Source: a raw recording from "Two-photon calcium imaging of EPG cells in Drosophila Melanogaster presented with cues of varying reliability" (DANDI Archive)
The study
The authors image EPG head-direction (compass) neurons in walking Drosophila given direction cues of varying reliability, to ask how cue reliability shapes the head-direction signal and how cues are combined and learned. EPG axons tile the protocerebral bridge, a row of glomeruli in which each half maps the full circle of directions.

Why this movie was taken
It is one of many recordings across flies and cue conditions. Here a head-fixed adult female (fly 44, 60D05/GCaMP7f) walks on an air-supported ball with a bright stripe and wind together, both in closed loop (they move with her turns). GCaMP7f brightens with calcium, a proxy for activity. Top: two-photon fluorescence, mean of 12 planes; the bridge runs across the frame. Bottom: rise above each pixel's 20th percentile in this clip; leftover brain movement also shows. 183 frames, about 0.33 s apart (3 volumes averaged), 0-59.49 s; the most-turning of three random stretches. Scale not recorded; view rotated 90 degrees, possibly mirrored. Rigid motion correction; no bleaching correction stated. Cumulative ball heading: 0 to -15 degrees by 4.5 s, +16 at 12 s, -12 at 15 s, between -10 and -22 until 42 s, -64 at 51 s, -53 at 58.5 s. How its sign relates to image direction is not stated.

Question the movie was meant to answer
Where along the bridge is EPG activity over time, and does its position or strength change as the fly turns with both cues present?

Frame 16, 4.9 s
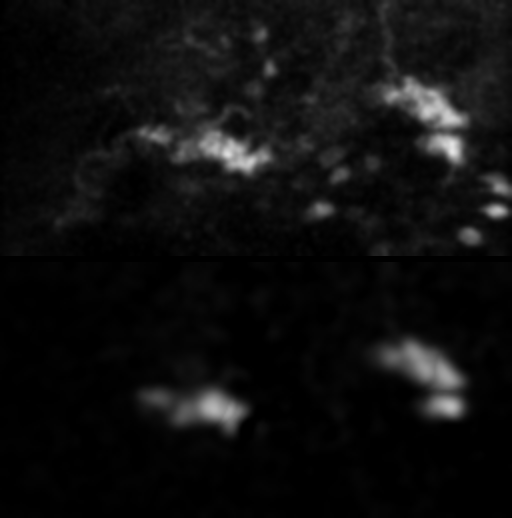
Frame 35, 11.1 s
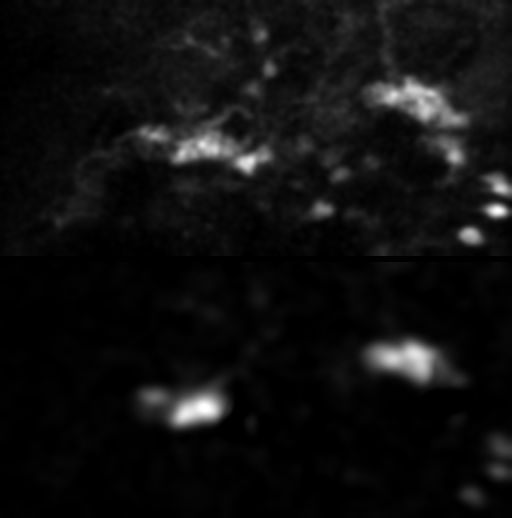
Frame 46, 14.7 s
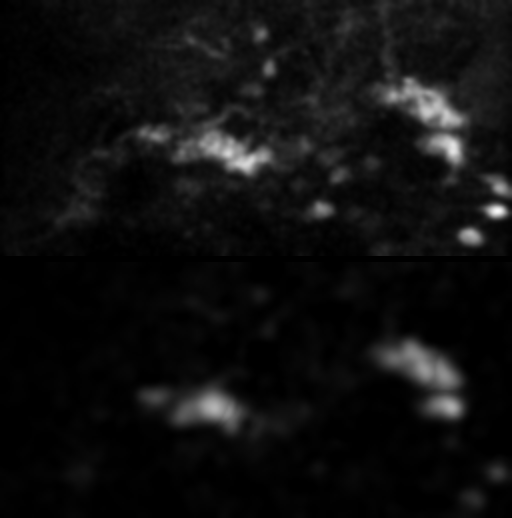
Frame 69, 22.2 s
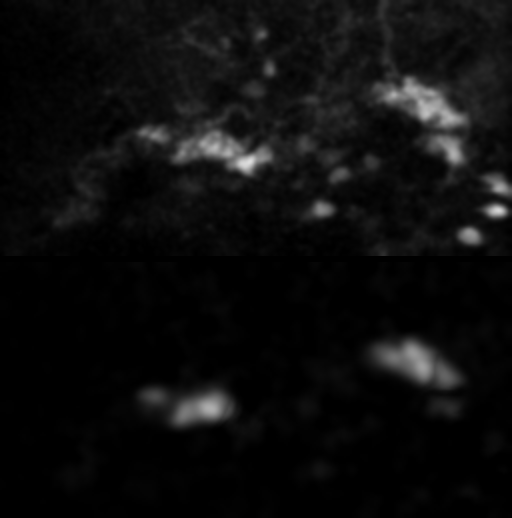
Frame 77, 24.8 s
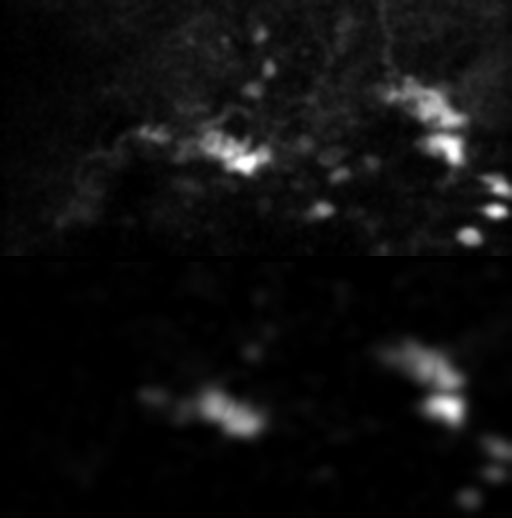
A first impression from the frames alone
The bump brightens in place just before it moves in three of the outward shifts. Seen: both main clusters are brighter at 3.3 s than at 1.6 s, at 23.5 s than at 22.2 s, and at 42.5 s than at 40.5 s, each time at or near the held position and within about 1 s or so of an outward shift. The same glomeruli are compared, so their baselines cancel. The notes describe the 42 s case, and mention the 23.5 s brightening only as part of a backward slip. Known: EPG bumps are brighter with faster turning. Inference: the gain rise may mark the start of walking or turning, or a preparatory drive that arrives before the bump is rotated. Heading is listed only every 1.5 s, so the order relative to the turn is unknown. Three events could be chance.

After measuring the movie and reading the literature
Compass signal brightens about when it starts moving
In one walking fly, the compass signal brightened by roughly 20-30% at its peak around three of its shifts, starting within about one frame (a third of a second) of the first detectable movement of the signal, so these data cannot show a warning before the turn, and a brighter compass during turning is already known.

The test that would decide this claim, amplitude against full-rate ball yaw and forward speed, cannot be run on the clip. The test that can, the order of brightness and bump position, is unresolved and leans slightly against my own reading: the summed signal crosses threshold one frame before phase in 2 of 3 events, the peak index in 1 of 3. One frame is a third of a second, and the sum is the least noisy index.

The compass is a bump of EPG activity on the protocerebral bridge. The first reader saw it brighten at a held position before three outward shifts. The brightening is real in 3 of 3: the peak index rose 31%, 19% and 28%, the summed signal 15%, 4% and 12%, against a largest still-period peak change of 7.5%.

"In place" is too strong. All three intervals contain bump displacement beyond still noise: a step in the first, a small backward slide in the second, a 20-degree excursion and return in the third. Only the third shows a large gain rise at near-matched position. Yet rises of 8-11% (frames 6-9) and 4-12% (69-72) occur with phase inside noise, which favours the first reader.

The order does not generalise: 5 of 13 shifts from stillness over six movies had a rise, 0 of 5 in the other four flies, and two outward shifts here had none. Within this fly, 2 of 8 had a clear rise, rare in still frames without a shift.

I favour movement-linked gain, at about 65%. After position correction, amplitude peaks 2-5 frames after bump speed in 6 of 6 movies, but above chance in only 4 of 6; uncorrected, 1 of 6; rises coincide with bump movement above chance in 2 of 6. Correlation with listed heading is about 0.1 in this movie. The cause is untested.

Could the processing have produced it? The rise itself is unlikely to come from it. The order could: three volumes are averaged per frame, twelve planes per image, GCaMP7f is slow, and the baseline choice moves the peak-index onset. The clip is one minute, chosen for turning, and axial motion cannot be seen in a plane average.

The nearest opened paper, PMC9729112, reports EPG amplitude correlated with rotational speed, largely dependent on ExR2 dopamine neurons; PMC5440168 reports the same gain relation. The source paper compares amplitude across cue conditions; I found no onset alignment in passages read, and its figures were unavailable. What is left is only whether gain leads phase by less than a frame.

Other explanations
1. Gain rise before the bump is rotated (preparatory or other). For: summed signal first by one frame in 2 of 3 events; early rises in events 1 and 2 with phase inside noise; pre-shift rises in this fly (2 of 8 clear). Against: no resolution below 0.33 s and a more sensitive index; shifts at 13.1 and 49.7 s without a rise; 0 of 5 in the other flies; P-EN spikes follow rotation by about 0.12-0.13 s, which speaks only to that input. About 10%; a true preparatory drive would also need full-rate yaw.
2. General locomotor or arousal gain (forward walking, grooming). Would naturally raise gain without moving the bump, so it fits the early rises. Not testable here. About 17%.
3. Position or shape effect: phase explains 43% of sum and 19% of peak variance before 44 s; event 2's sum rises 4% while its peak rises 19%. Event 3 at near-matched phase still rises 12% (sum). About 5% alone, contributes to events 1 and 2.
4. Motion, focus, bleaching, display: small shifts, steady background, opposite-signed changes along the bridge, fixed contrast. Axial motion not excluded. About 3%.
Selection of three events out of a few shifts affects the order claim, not the brightening.

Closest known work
Nearest: PMC9729112 (opened by keyword): EPG bump amplitude correlates with rotational speed, said to confirm previous reports; hyperpolarizing ExR2 dopamine neurons almost eliminates the correlation. Same: brightening tied to turning, same cells. Differs: speed-binned averages, not aligned to shift onset.
PMC5440168 (opened by keyword): E-PG bump amplitude, not width, varies with angular velocity (Fig. 9D,E, ellipsoid body); a supplement quantifies bridge transients by turn speed; P-EN spikes follow rotation.
PMC10881393, PMC10168698: titles and abstract openings only.
Left as new: nothing established; only the unresolved sub-frame order of gain and phase.

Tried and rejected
My first reading, that the bump was already moving whenever it brightened: the onset test does not support it for event 2, and for the sum in event 3. Hand-drawn ROIs, replaced by bins. Windowed heading correlation: finds r 0.6-0.7 elsewhere, almost nothing in main. Uncorrected frame-rate lags: 1 of 6 movies beats circular shifts. Automatic shift detector: finds one of the three events; thresholds mine. Amplitude-rise list: coincidence with movement above chance in 2 of 6. Phases for bridges that are partly dim (rec_15981951, rec_15981957) are approximate; left and right phases drift apart in rec_15981957.

